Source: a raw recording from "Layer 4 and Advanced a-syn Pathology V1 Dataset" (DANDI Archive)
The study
Alpha-synuclein preformed fibrils, which seed Lewy-like aggregates, were injected into mouse primary visual cortex (V1), and neuronal calcium was imaged there in vivo, in layer 4 at 3-6 months and, in Thy1-jRGECO1a mice, at an advanced stage (11-13 months).

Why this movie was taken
It is one of many recordings made to follow cortical activity; nobody chose it for what it shows. It is a spontaneous activity run in live mouse 1160, 12 months after injection; the file does not say whether fibrils or control. Two-photon imaging of jRGECO1a, a red calcium indicator in excitatory neurons that brightens when they fire and does not label aggregates. Left: fluorescence, fixed contrast. Right: dF/F of the same field against each pixel's 30th percentile in this clip, 0% (black) to +37% (white); fine speckle is noise, embossed edges are tissue motion. The 150 frames run 0-59.6 s, about 0.4 s apart, each averaging 4 raw frames (10 Hz; raw frames 2371-2970 of 3000), so fast events are blurred. Frames were rigidly aligned (largest shift 7 px) and smoothed in space and time. Scale not recorded; view may be rotated or mirrored.

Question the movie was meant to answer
What spontaneous calcium activity, if any, do neurons in this field show, where and when?

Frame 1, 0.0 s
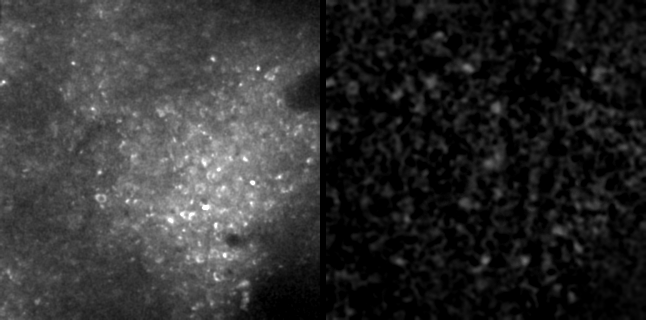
This is a population of excitatory neurons in the visual cortex of a live mouse, set in a felt of dendrites and axons (neuropil) that gives the diffuse glow between them. When such a neuron fires, voltage-gated channels admit calcium, jRGECO1a binds it and brightens, and pumps and buffers then clear the calcium over some hundreds of milliseconds. Several cells appear as rings because the indicator fills the cytoplasm and is largely excluded from the nucleus. Small, steadily bright bodies may be strongly expressing cells or, as reported for jRGECO1a in other work, indicator accumulated in lysosomes; brightness alone does not show that they are firing. The dark, sharp-edged gaps are probably blood vessels, which lack indicator or shadow the tissue beneath.

The run asks how these neurons fire without a deliberate stimulus, a year after injection. Seeded alpha-synuclein could alter synapses and excitability, but aggregates are unlabelled and the treatment is unknown, so no effect can be assigned here.

At this moment the network is mostly quiet. Only a few scattered, roughly soma-sized spots rise modestly above baseline, perhaps weak firing or decaying calcium from earlier spikes, and neither the neuropil nor the population is active together. One frame cannot separate the faintest spots from noise.

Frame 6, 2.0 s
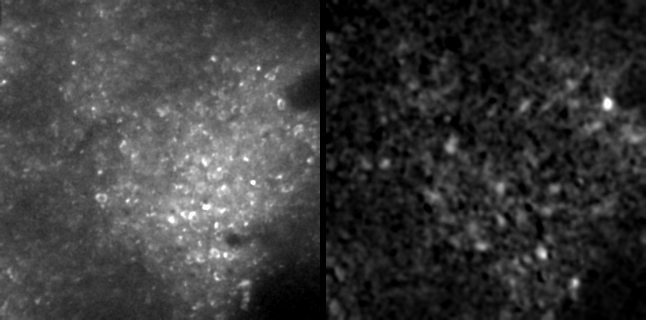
The neurons are firing sparsely and in turn, and then the surrounding neuropil brightens. One cell that was faintly raised in the last note climbed within 0.4 s and returned to baseline by about 1.2 s, so that spot was probably a real calcium transient. Around 0.8-1.2 s the whole field sank to its lowest level, with almost no cells active. From there a neuron beside the small round vessel rose and stayed up. The ring-shaped neuron at the edge of the large vessel began to rise at about 1.6 s and is now the strongest responder, its cytoplasm visibly brighter in the fluorescence too, consistent with a short burst of spikes.

By 2.0 s a weaker, diffuse rise covers much of the field. Shared synaptic input depolarising many dendrites and axons could produce this dip and rebound, as in cortical population fluctuations seen elsewhere. Slight tissue movement, suggested by dark edges around some cells, could contribute, so a network event remains tentative.

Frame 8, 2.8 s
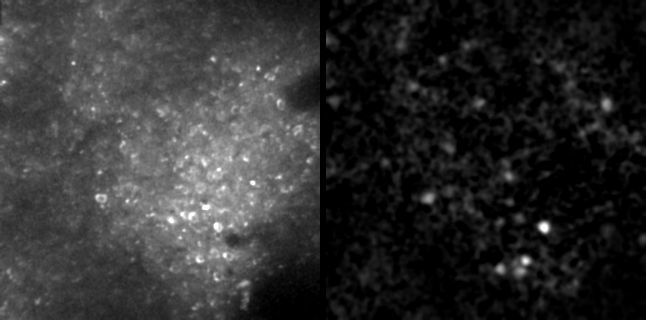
The diffuse activity subsides while firing passes to a different set of neurons. The neuropil stays raised at 2.4 s, then drops across the field by 2.8 s, so the earlier rise was brief. Shared synaptic drive may have ended, letting dendrites and axons clear calcium, though a small focus shift could also lower the whole field.

The neuron at the large vessel's edge holds its signal to 2.4 s and then dims by 2.8 s, as expected if its burst stopped and pumps are removing calcium. The earlier responder near the small round vessel also fades. A different neuron next to that vessel, only weakly raised at 2.4 s, jumps to the strongest response and visibly brightens in fluorescence, so it probably fired several spikes. A few cells close by are also up, one already by 2.4 s. Because these cells rise while the neuropil falls, their signals are not simply neuropil glow, but synaptic coupling between them cannot be inferred.

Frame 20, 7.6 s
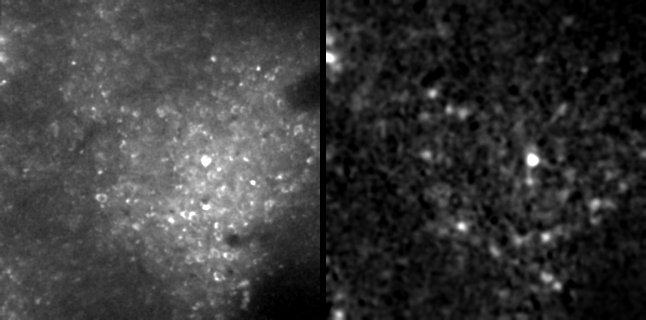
Firing keeps passing between small sets of neurons, then one neuron discharges far more strongly than any seen so far. The neuron next to the small round vessel holds its peak through 3.2 s and loses about half its signal by 4.0 s, but then stays on a plateau above the local neuropil until about 5.6 s. In Thy1-jRGECO1a mice the somatic signal halves within 110-180 ms of the last response (PMC6181368), so this cell probably kept spiking at a low rate. Another neuron in the same region peaks near 3.6 s and is gone by 4.8 s.

At 4.4 s nearly the whole field is at its floor, yet these two cells and a third toward the upper vessel stay up. By 5.2 s the diffuse signal returns as widely spaced neurons activate; two of them, far from the small round vessel, top the scale by 5.6 s and are still strong at 6.0 s. By 6.8 s most are quiet.

From 7.2 s a previously inconspicuous central neuron rises, and by 7.6 s its whole soma is alight, probably in a high-frequency burst. A short streak beside it may be its dendrite. Scattered cells and neuropil rise too, suggesting shared drive, although a small focus shift could produce some weaker spots.

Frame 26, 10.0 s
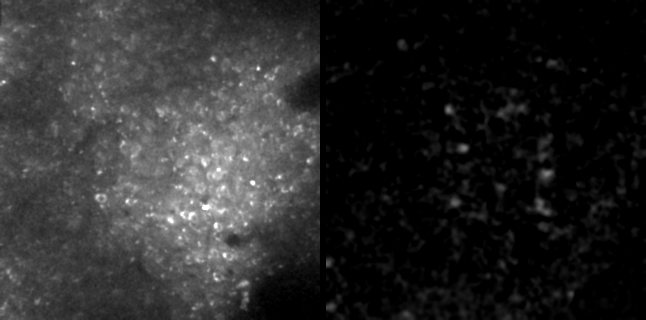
The central neuron ends its strong discharge while other cells take turns firing. Its soma stays above the top of the dF/F scale until 8.8 s, so its true peak is hidden. It then dims at 9.2 s, is weak at 9.6 s and reaches baseline by 10.0 s. Spiking probably continued or tapered over that first second, before pumps and buffers cleared the calcium. The fine streak and small spot beside it fade by 8.4-8.8 s, ahead of the soma. This fits a thin dendrite, whose high surface-to-volume ratio speeds calcium clearance, though the spot could be a separate cell.

Two widely separated neurons, one near the small round vessel, are strongest at about 8.8-9.2 s and then decline. A close neighbour of the central cell also rises from 8.4 s and outlasts it. The neuropil is modestly raised at 8.8-9.2 s, then nearly the whole field falls toward its floor by 10.0 s. Cells and steadily bright bodies stay as sharp and stand out as clearly as in other still moments, so this drop is better read as shared drive ending in the dendrites and axons than as a focus shift.

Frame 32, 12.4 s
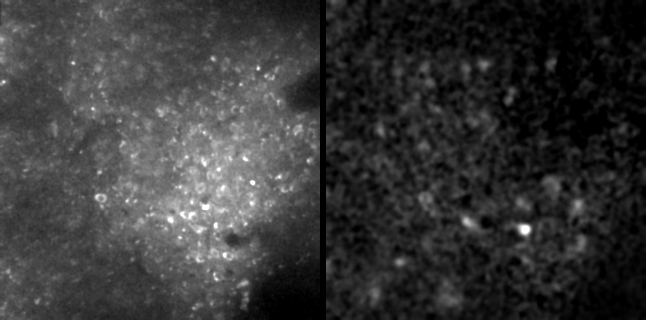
The network falls almost silent, then single neurons fire before activity returns across the field. From 10.4 to 11.2 s nearly all cells and neuropil sit at their floor, resembling the low-input pauses of cortical population activity in other recordings. Steadily bright bodies keep their full contrast through the pause, which argues against a focus shift. During it, one neuron begins rising at 10.8 s and is bright by 11.2 s, so a cell can fire while the shared signal is absent. A neighbour follows and is clearest at 11.6 s. Both are dimming by 12.0 s, so they probably fired brief bursts.

The diffuse signal reappears at 11.2 s in the corner above the upper vessel, spreads field-wide by 12.0 s, and by 12.4 s has faded first around that corner. This could be synaptic drive sweeping across the tissue, but a slight tilt would look similar.

With this return, a neuron near the small round vessel climbs from 12.0 s to top the scale at 12.4 s, indicating a strong burst, while a more distant elongated signal rises less. The isolated ring-shaped neuron brightens weakly, mainly in its cytoplasm.

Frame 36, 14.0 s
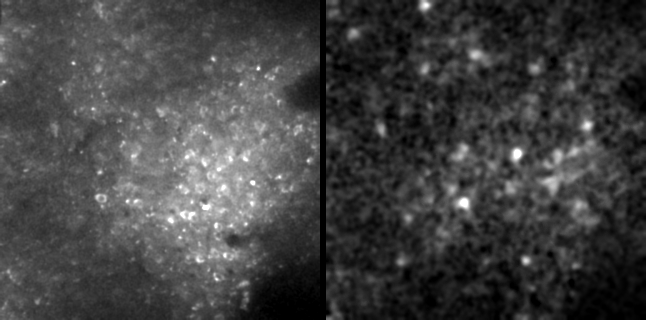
The network goes from a moderate, uneven level of activity into its most widely shared rise so far, with many separated neurons becoming active within about 0.8 s. The neuron near the small round vessel stays at top of scale through 12.8 s, then declines over the next 0.8 s, so its burst was brief. Meanwhile the neuropil remains modestly raised over most of the field; only the tissue below and around the upper vessel is near its floor at 12.8-13.2 s.

At 13.6 s scattered neurons and the neuropil rise together, and the quiet region by the upper vessel now joins in. One cell peaks then and is already fading at 14.0 s, while two others climb from little or no signal at 13.2 s to the top of the scale by 14.0 s, probably strong bursts. This staggered order suggests that common synaptic drive raises excitability while each cell fires on its own schedule.

Oblique streaks also strengthen toward one side and could be calcium in dendrites or axons, or the edge of a vessel. The tissue stays sharp and in register throughout, so this rise is unlikely to be a focus effect.

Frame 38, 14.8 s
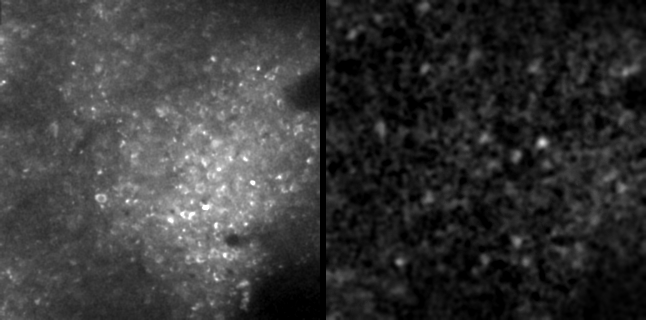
The shared rise ends within 0.8 s as a different neuron starts to fire. Most cells and the neuropil lose signal steadily through 14.4 s, and by 14.8 s the diffuse level is back to about what it was before the rise, still above the silent floor. This is as expected if common synaptic drive ended and pumps cleared the calcium.

The two strongest neurons end differently. One dims by 14.4 s and is close to baseline at 14.8 s, while the more central one still tops the scale at 14.4 s before dropping to a weak remnant, so it probably kept spiking longer. Near that remnant, a neighbour inconspicuous at 14.4 s becomes the strongest responder at 14.8 s, its soma also brighter in fluorescence. This is the close neighbour of the neuron that discharged at 7.6 s, so it has now fired at least twice. Its rise against the falling field suggests its own burst, though it does not show that another cell drove it.

The oblique streaks fade along with the neuropil, which fits calcium clearing from dendrites or axons; the tissue is no sharper or blurrier than before.

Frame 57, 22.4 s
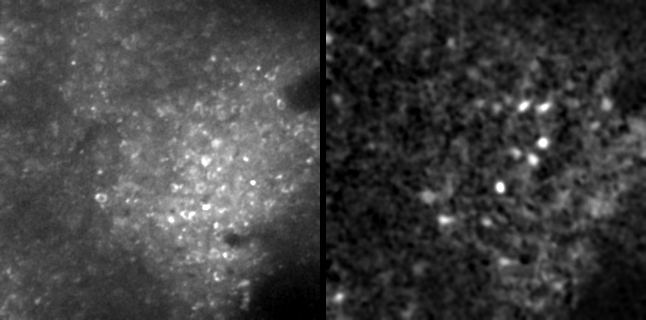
The network runs through one-at-a-time firing over a waxing and waning background, then the brain moves and a cluster of central neurons is strongly active. At 16.0-16.8, 17.2 and 18.4 s the leading signal comes each time from a different soma between the two large vessels, so these cells probably fired separate brief bursts. The neuropil rises with the first of them at 16.0-16.4 s, is low at 17.2-19.2 s, and by 20.0 s is broadly and clearly raised, as if shared synaptic input dropped out and returned.

From about 20.4 to 21.6 s structures smear along one direction, most at 20.8-21.2 s, so the mouse probably moved. As the smear clears, the central neuron that discharged at 7.6 s again tops the scale, from 21.6 to 22.4 s, with its whole soma bright, and its close neighbour that led at 14.8 s joins by 22.4 s. At least three other somata do the same. Two of these cells have fired before in still tissue, so real bursts are likely. Movement raises V1 excitatory activity in other mice, though less in darkness (PMC5030095), so arousal-related drive is plausible. The picture is still slightly blurred, so the patchy neuropil rise and weaker spots may be partly tissue displaced in focus.

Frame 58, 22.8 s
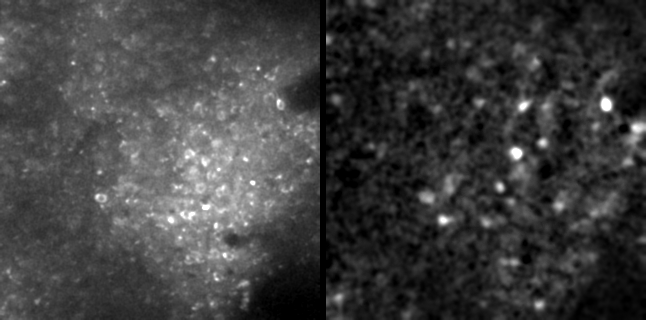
Firing passes to other neurons as the strongly active cluster breaks up. The ring-shaped neuron at the edge of the upper large vessel, last prominent near 2 s and only beginning to rise at 22.4 s, now tops the dF/F scale and its whole cytoplasmic ring brightens in fluorescence, so it probably fired a burst. A central ring-shaped cell, one of the two strongest in the shared rise at 14.0 s, does the same, while two neurons nearer the middle of the field stay raised.

Of the cells that led at 22.4 s, one persists and two dim but remain clear, while the 7.6 s neuron and an elongated neighbour of the persisting cell fall to weak remnants. These declines are no quicker than the same central neuron's after its earlier burst in still tissue, when it lost most of its signal in 0.8 s. jRGECO1a in Thy1 mice halves in under 0.2 s (PMC6181368), so ordinary clearance can account for them, and the reading of real bursts holds. The patch at the field's edge, paired with a dark spot, may be displacement, and slight blur remains, but arousal-related drive is still a good candidate for the shared episode.

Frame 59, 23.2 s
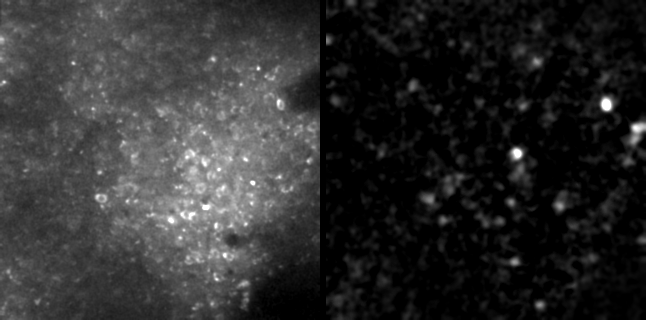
The network falls back toward quiet, leaving two neurons strongly active. The ring-shaped neuron at the upper vessel's edge still tops the dF/F scale, and the central ring-shaped cell is nearly as strong, so both probably kept spiking after 22.8 s. With a signal half-life under 0.2 s, leftover calcium alone would have dimmed them. Their persistence while the neuropil drops toward its floor strengthens the reading that they truly fired. A patch at the field's edge below the upper vessel also stays bright and no longer fits pure displacement, since the tissue is coming back into register; it could be a cell or its processes. A faint patch beside the central cell also remains and could be its dendrite or out-of-focus neighbours.

The other responders of the last second weaken together, most to weak remnants or background within 0.4 s, as clearance after brief bursts would produce. A moderately raised neuron nearer the small round vessel fades less. Shared or arousal-related drive has probably ended. The tissue is getting sharper at this moment, so a loss of focus is a poor explanation for the field-wide fall.

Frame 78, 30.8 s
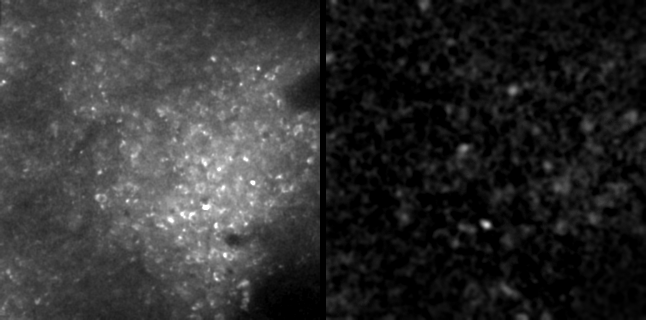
The network falls into its deepest quiet so far, then its diffuse activity returns abruptly and only sparse, modest firing follows. Both strongly active ring-shaped neurons dim at 23.6 s, and by 24.4 s only a faint remnant is left at the upper vessel's edge, as calcium clearance would give once bursts end.

From 23.6 to 25.2 s nearly all cells and neuropil are below baseline, and the glow of the tissue is up to about 14% under its usual level. Steadily bright bodies keep their full contrast and sharpness meanwhile. Blood absorbing light would have dimmed them equally, and defocus would have blurred them, so withdrawn synaptic drive to dendrites and axons is the better explanation. It also implies that the usual baseline glow contains ongoing activity.

The diffuse signal climbs back between 25.2 and 26.0 s, then wavers, lowest at 28.4 s and highest at 30.0 s. At 28.8 s a patch broader than a soma lights between the large vessels, perhaps local dendrites or an out-of-focus cell. Single neurons take turns: one leads at 28.8 s, another at 30.0-30.4 s, and by 30.8 s a third, on the far side of the small round vessel from the large one, probably fires a brief burst.

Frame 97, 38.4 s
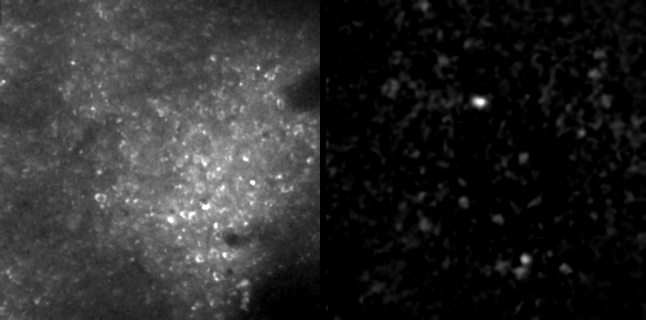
The network returns to sparse firing while its diffuse signal waxes and wanes, then two neurons fire strongly around the start and end of a deep lull. Neuropil is raised at 32.0 s, mainly toward the upper vessel, but by 34.4 s the glow favours the opposite side. Shifting synaptic drive could do this, as could a slight tilt. Scattered somata respond moderately at 33.2 s and are weak or gone by 34.4 s. A streak at the field's edge at 33.2 s may be displaced tissue.

The ring-shaped neuron at the upper vessel's edge, modestly active at 32.0 s, starts rising at 36.4 s and tops the scale by 36.8 s, when neuropil around it is still raised. By 37.2 s nearly the whole field has dropped to its floor, yet this cell stays at top of scale with its ring bright in fluorescence, and it dims by 37.6 s. So it fired as shared drive was ending, and outlasted it briefly.

At 38.0 s, with almost everything else still dark, a different neuron far from both vessels rises, and it tops the scale by 38.4 s, a burst begun without any shared rise. A ring-shaped cell near the small round vessel then rises moderately. Steadily bright bodies keep their contrast through the lull, so it was not a focus shift.

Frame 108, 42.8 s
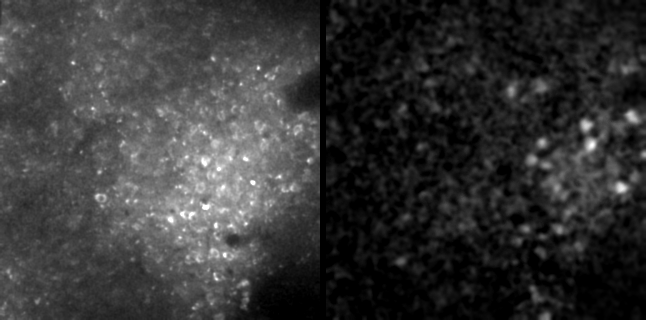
The network drops back to sparse firing, then a local group of neurons activates together. The neuron that led at 38.4 s is clearly dimmer by 39.2 s and gone by 40.0 s, consistent with calcium clearing after a burst. Diffuse neuropil signal is raised at 38.8-39.2 s, but the whole field is near its floor by 40.0 s. Only a few somata then respond modestly; one, on the upper vessel's side, holds its signal from 40.8 to 41.2 s. By 41.6 s the field is silent again.

Out of that silence, a single central neuron leads at 42.0 s, peaks at 42.4 s and is still active at 42.8 s, when at least four others between the two large vessels become brighter than it. It is the close neighbour of the 7.6 s neuron, seen firing several times before. The neuropil between the vessels rises most, unlike the earlier scattered rises, so shared local input or recurrent excitation probably drives this patch. The early neuron need not have triggered it. Steadily bright bodies hold their contrast in every part of the field, so a focus tilt is an unlikely source of the glow or the compact, strong peaks.

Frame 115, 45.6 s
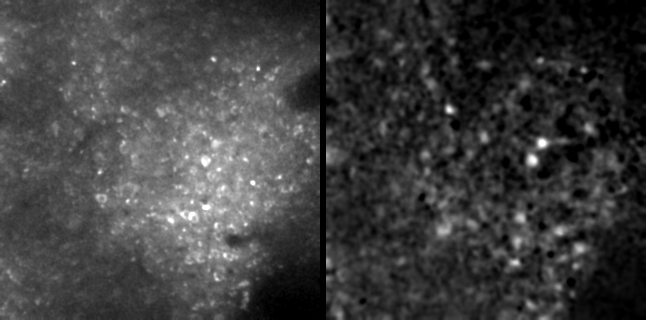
The locally active group winds down, then two adjacent central neurons fire strongly while the diffuse signal slowly builds. The group and its neuropil are little changed at 43.2 s, weaken at 43.6 s and are mostly gone by 44.0 s, as expected if shared drive ended and pumps cleared the calcium. A neuron beside the small round vessel peaks briefly at 43.6 s. One neuron of the central pair, dimming at 42.8-43.2 s, climbs again to a clear peak at 44.0 s while the neuropil is low, so it fired a second burst within two seconds.

From 44.4 s its neighbour, the cell that discharged at 7.6 s, brightens, and by 44.8 s it far exceeds it, its whole soma alight through 45.2 s, suggesting sustained high-frequency spiking. A thin process extends from this soma toward the small round vessel, in the same place as the streak at 7.6 s, which strengthens the reading of a dendrite carrying calcium. It fades by 45.6 s, while the dimming soma is still bright. The order does not show that one cell drove the other.

Neuropil rises steadily from 44.4 to 45.6 s, when the first neuron brightens again and many spots appear. Dark patches beside cells then indicate tissue movement, so its new sideways streak and the weaker spots may be partly displacement.

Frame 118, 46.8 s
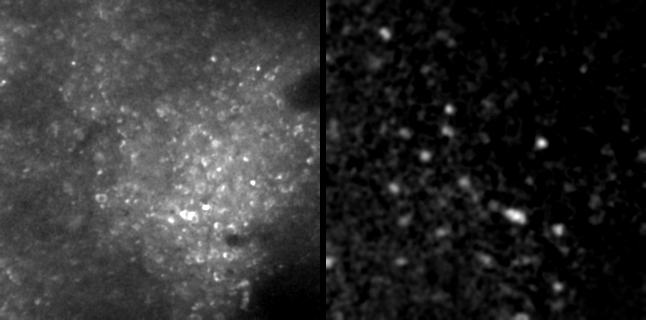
The network's diffuse activity collapses while a few neurons keep firing strongly. In the central pair, the neuron that discharged hardest falls to near background by 46.0 s. Calcium clearance explains this, though residual movement may have sharpened the last step. Its neighbour tops the scale through 46.4 s and only starts to dim at 46.8 s, so it probably fired a longer burst. Its sideways streak fades along with the dark patches beside cells, which favours displaced tissue, although a dendrite clearing its calcium first remains possible.

A ring-shaped neuron near the small round vessel, modestly raised at 45.6 s, reaches top of scale at 46.0-46.4 s. By 46.8 s its signal extends over an adjoining ring-shaped soma, visible in fluorescence too, so this second cell probably joined later; coupling between them cannot be inferred.

Neuropil empties first on the upper vessel's side, while the opposite side keeps a weak glow and several moderately active somata. Synaptic drive may have lasted longer there, but a slight tilt could look similar.

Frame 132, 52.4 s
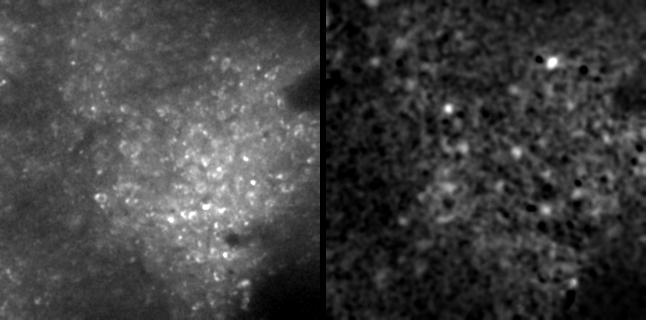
The network passes through a sustained shared rise and a lull, with individual neurons firing on separate schedules, and then the tissue shifts. The persistent neuron of the central pair dims at 47.2 s, then climbs again to the top of the scale by 48.0 s and holds it to 48.8 s before fading by 49.6 s. It therefore fired afresh, its fourth burst since 42 s, roughly one every two seconds, without quite returning to baseline between them.

By 48.0 s neuropil returns along with several somata near the small round vessel, and it stays raised to about 50.0 s. One member of the adjoining ring-shaped pair, only moderately raised at 48.8 s, is the strongest cell at 49.6 s. Its partner stays quiet, so their earlier joint activity does not make them a fixed unit. Most activity is weak by 50.4 s, as if shared drive lapsed. A distant neuron, strong until about 49 s, rises again by 50.8 s and then stays bright to 52.4 s, so it probably kept spiking.

At 52.4 s neuropil rises and a ring-shaped cell toward the upper vessel, also active at 40.8-41.2 s, tops the scale. It was faintly raised beforehand, so firing is likely, but nearby steadily bright bodies lose about 40% of their contrast, so a focus shift contributes to this change, especially the diffuse part.

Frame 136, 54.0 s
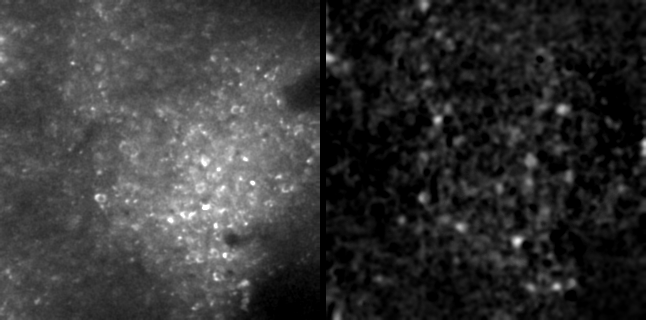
The network's shared rise peaks and subsides while the tissue is out of its usual focus, so only part of it can be credited to firing. At 52.8 s the neuropil reaches its brightest level of the clip so far, just when steadily bright bodies are faintest, and a central ring-shaped neuron and another far from both vessels climb to the top of the dF/F scale. Common synaptic drive could do this. Both fade within about 0.8 s of their peaks, at a pace ordinary for jRGECO1a, and the central one fired and faded similarly at 14.0 and 22.8 s in better-focused tissue, so real bursts are likely.

The ring-shaped cell toward the upper vessel declines from 53.2 s and is weak by 53.6 s, also as after a burst. The dark spots where steadily bright bodies had faded only partly fill back in by 54.0 s, so the plane has not fully returned. One neuron at the field's edge tops the scale from 53.2 to 53.6 s as the neuropil falls; it was also strong at 14.0 s, which favours a burst over displacement.

By 54.0 s only scattered somata are modestly active, including a different ring-shaped cell nearer the upper vessel and one near the small round vessel.

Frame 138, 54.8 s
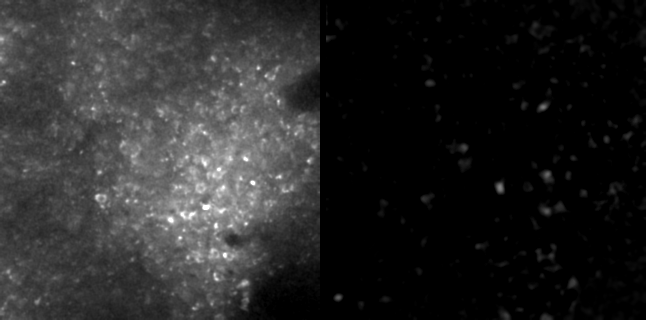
The network drops into another deep lull, while a few neurons go on firing or still hold calcium. Neuropil signal weakens by 54.4 s and reaches its floor nearly everywhere by 54.8 s, as if shared synaptic drive lapsed. Most bright bodies stand out at least as clearly as before while this happens, so a new focus loss or light absorbed by dilated vessels explains the fall less well.

Against it, a central neuron that was only faintly raised at 54.0 s becomes the strongest at 54.4 s and is dimmer, but still leading, at 54.8 s, so it probably fired a brief burst as calcium clearance began. It was one of the cluster active at 22.4 s. The leader near the small round vessel fades progressively to background, consistent with a finished transient. The ring-shaped cell nearer the upper vessel also fades, while an elongated signal just beside it appears at 54.4 s and persists weakly. This cell too was bright at 22.0-22.4 s, so its earlier signal was probably firing rather than tissue displaced into view. Two somata between the field's centre and the small round vessel stay modestly raised in the otherwise silent field, so their signals are not simply neuropil glow.

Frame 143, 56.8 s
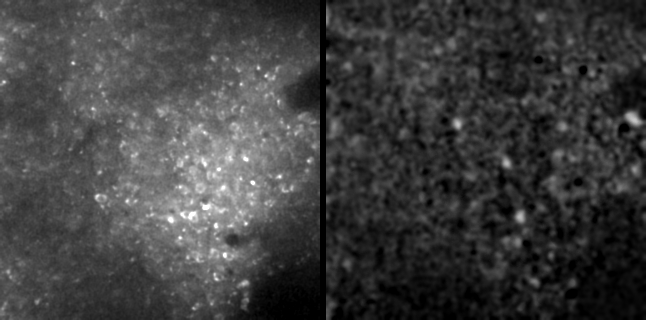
The network's deep lull becomes an almost complete loss of signal, then a diffuse rise returns. By 55.2 s the central neuron still leading at 54.8 s and nearly all other cells and neuropil are below display level, and remain so to 55.6 s, with the tissue's glow about 13% under its usual level. Moderate transients vanishing within 0.4 s is ordinary for jRGECO1a in Thy1 mice, whose signal halves in under 0.2 s (PMC6181368). Bright bodies keep their contrast and sharpness, which blood absorption or defocus would have lowered, so ended firing and withdrawn synaptic drive are the better explanation. The silence is as deep as the one at 24-25 s.

From 56.0 s a central neuron climbs progressively to 56.8 s, firing as drive returns. By 56.8 s two other neurons, one near the small round vessel, are as strong and neuropil is raised broadly, most on the side away from the lower large vessel. The tissue is steady through this rise; the few bodies that look dark never fully recovered from the shift at 52-54 s. A signal beside the upper vessel strengthens in step with the neuropil and lies where one was bright at 50.8-51.2 s. It could be an active cell or process, with some displacement at its dark edge.

